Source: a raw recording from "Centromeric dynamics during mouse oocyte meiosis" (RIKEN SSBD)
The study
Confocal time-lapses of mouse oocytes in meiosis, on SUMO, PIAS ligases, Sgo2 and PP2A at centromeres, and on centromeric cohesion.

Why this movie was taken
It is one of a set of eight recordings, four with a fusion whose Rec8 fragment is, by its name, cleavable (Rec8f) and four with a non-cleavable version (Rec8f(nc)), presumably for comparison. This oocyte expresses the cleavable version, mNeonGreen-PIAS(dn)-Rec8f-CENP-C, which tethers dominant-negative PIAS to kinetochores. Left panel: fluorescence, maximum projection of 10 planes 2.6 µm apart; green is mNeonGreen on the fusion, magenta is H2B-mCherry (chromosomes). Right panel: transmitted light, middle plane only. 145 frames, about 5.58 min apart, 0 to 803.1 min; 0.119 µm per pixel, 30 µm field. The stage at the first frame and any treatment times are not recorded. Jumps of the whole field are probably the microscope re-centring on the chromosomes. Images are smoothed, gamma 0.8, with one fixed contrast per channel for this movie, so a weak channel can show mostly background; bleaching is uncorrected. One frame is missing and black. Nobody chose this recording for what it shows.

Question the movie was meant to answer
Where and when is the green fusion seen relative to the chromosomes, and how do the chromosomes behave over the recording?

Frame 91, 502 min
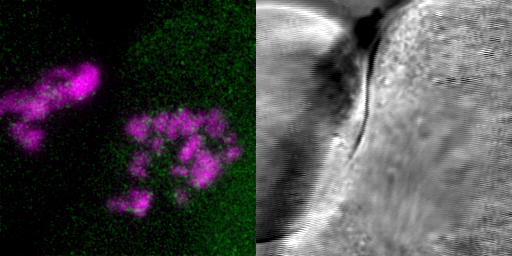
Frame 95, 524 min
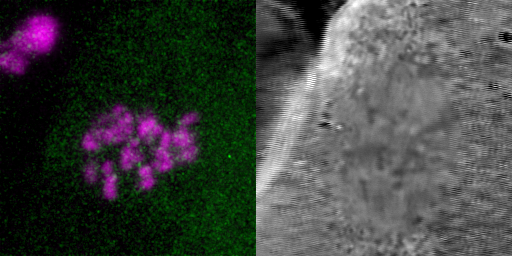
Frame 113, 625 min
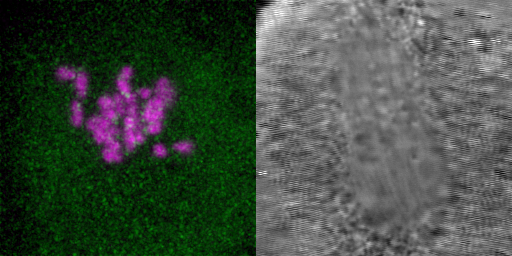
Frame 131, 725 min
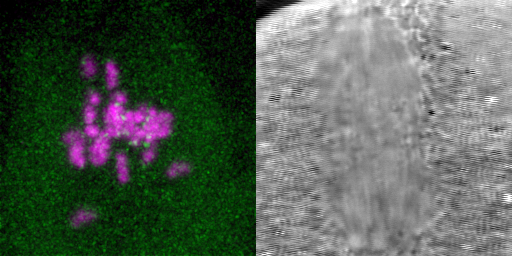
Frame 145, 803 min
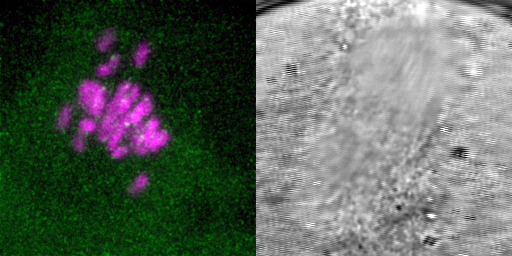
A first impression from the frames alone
Meiosis II chromosomes keep escaping the equator as single rods, so sisters have probably separated before anaphase II. Seen: from 591 min small single bodies lie beyond both sides of a mass that stays central. Different bodies are out at 591, 619, 641, 686, 725, 753 and 803 min, and the band partly re-forms at 708 and 736 min. Earlier notes put isolated strays at about 3% of the set's H2B signal. Known: a set of 20 sister pairs predicts 5% per pair and 2.5% per chromatid, and single chromatids cannot stably bi-orient. Inference: many strays are prematurely separated chromatids, perhaps because centromeric cohesion protection failed. The cause is not shown. There is no PIAS-free control, and an oocyte with the non-cleavable fusion also scatters.

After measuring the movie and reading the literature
Egg chromosome bodies wander before the second division
In this one mouse egg, small rod-shaped chromosome bodies lie off the middle of the second-division spindle in every frame for four hours, and most are too faint for full-size sister pairs, so some sister chromatids have probably, but not certainly, come apart too early.

The tests that would settle whether these are single chromatids, namely spreads or full 3D counts with centromere staining, cannot be run on a projected movie, and two checks that could be run did not favour it: counting bodies gave no excess over meiosis I, and absolute stray brightness is 0.37-0.48 of a bivalent, nearer the 0.5 of a pair than the 0.25 of a chromatid if staining is constant.

What is seen is firm. After an abnormal first division, the larger cell builds a meiosis II spindle with a persistent central mass, and in 45 of 45 frames from 101 to 145 small rods lie off it, on both sides in 31. Projection cannot make these bodies. Sampling every 5.6 min does not show any one of them going out and returning.

The case for chromatids rests on relative signal. Isolated bivalents in meiosis I carry 5.2% of projected H2B here, as 20 bivalents should. Strays carry 3.2%, with half the area. Compact chromosomes hide about 18% of their signal in projection in two sister movies; carrying that over gives about 2.6%. Total H2B climbs from 0.63 to 0.86 of its meiosis I level during meiosis II, so staining drifts, which weakens the absolute comparison; but the relative one assumes exactly 20 pairs, never counted. Strays have no or one green focus in 149 of 156 detections, from a faint label. I put about 60% on several strays being chromatids and 20% on most sisters being apart.

Among other movies, 2 of 2 scorable non-cleavable oocytes scatter and the 1 other scorable cleavable oocyte hardly does. In non-cleavable L3, isolated bodies go from 5.6% to about 2.9% of H2B within meiosis II, a clearer sign of pairs parting than anything in this movie. L34 has few strays, but they are as faint. The pattern is in the direction expected if kinetochore PIAS(dn) weakens cohesion, but four oocytes do not show it; residual green does not predict scatter; and there is no PIAS-free control. The cause is untested.

Novelty is low. The probable source, Ding et al. 2018, which I could not open, has centromeric cohesion loss on SUMO perturbation as its subject. PMC11442388, which I opened, tracked single chromatids in live mouse oocytes oscillating between the poles at metaphase II. What is left is a modest lead about variable protection by the cleavable linker, 1 of 2 oocytes scattering.

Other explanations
1. Intact pairs, especially small chromosomes, failing to stay aligned: about 30%. For: absolute brightness 0.37-0.48 of a bivalent, threefold range of mouse chromosome sizes, no excess of bodies. Against: the H2B share is shifted down across its range, narrow rods, few double foci.
2. Abnormal anaphase I leaving more or fewer than 20 pairs, with or without single chromatids: 15-20% as a main contributor (overlaps 1 and the main reading). The division here has a very large polar-body-like cell and trailing chromatin; a set above 20 pairs would make a 3.2% body a pair.
3. Cohesion fatigue in a long arrest, known in human mitotic cells (PMC3149067): about 10% as the cause; scatter starts within about 3 h of anaphase I, before a tidy plate.
4. Early anaphase II: under 3%; no two-mass split in about 245 min.
5. Imaging artefact producing the scatter itself: under 2%.
Percentages overlap.

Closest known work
Nearest opened: PMC11442388 (passages). Live Sycp3-null mouse oocytes with H2B-mCherry and CENP-C-EGFP: single chromatids cross the equator in prometaphase II, and at metaphase II 'either oscillated between the poles or remained stable within the metaphase plate'. Same stage and behaviour, with chromatids identified and tracked; differs in origin and in there being no PIAS construct. Left as new here: only variable scatter among cleavable PIAS(dn) oocytes, 1 of 2.
PMC12436617 (passages): many single chromatids in MII when cyclin B1-dependent separase inhibition is missing; spreads; cites Ding 2018.
PMC8629431 (passages): live bivalents turned into single chromatids after meiosis I once centromeric Rec8 is cleaved.
PMC5454377 (passages): aged mouse MII oocytes with misalignment and premature sister separation.
PMC3149067 (passages): scattering by partial cohesion loss in arrested human mitotic cells.
Ding et al. 2018: probable source, not opened.

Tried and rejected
Fixed threshold with a small-area limit: missed most strays; replaced by a relative threshold. Body counting by DoG peaks: no excess over MI, reported as evidence against; weak because L34 gives the same and the plate is unresolved. Absolute brightness: gives 0.37-0.48 of a bivalent, nearer a pair; H2B drift makes it indecisive, but it lowered the probability. Residual green as predictor of scatter: no consistent relation. Tracking bodies out and back: not done, 5.6 min sampling too sparse. The p value of 6e-28 treats repeated detections as independent and should not be relied on.
Projection: the 10-plane maximum projection cannot create bodies away from the mass, but it hides overlapping signal in the plate (raising stray percentages), and 2.6 µm spacing can lose signal from out-of-plane strays (lowering them). Smoothing and gamma (inverted here) make H2B values approximate. No averaging or excerpting affects the scatter; frame 17 is the only black frame and late saturation is at most 0.4% of panel pixels in sampled frames.

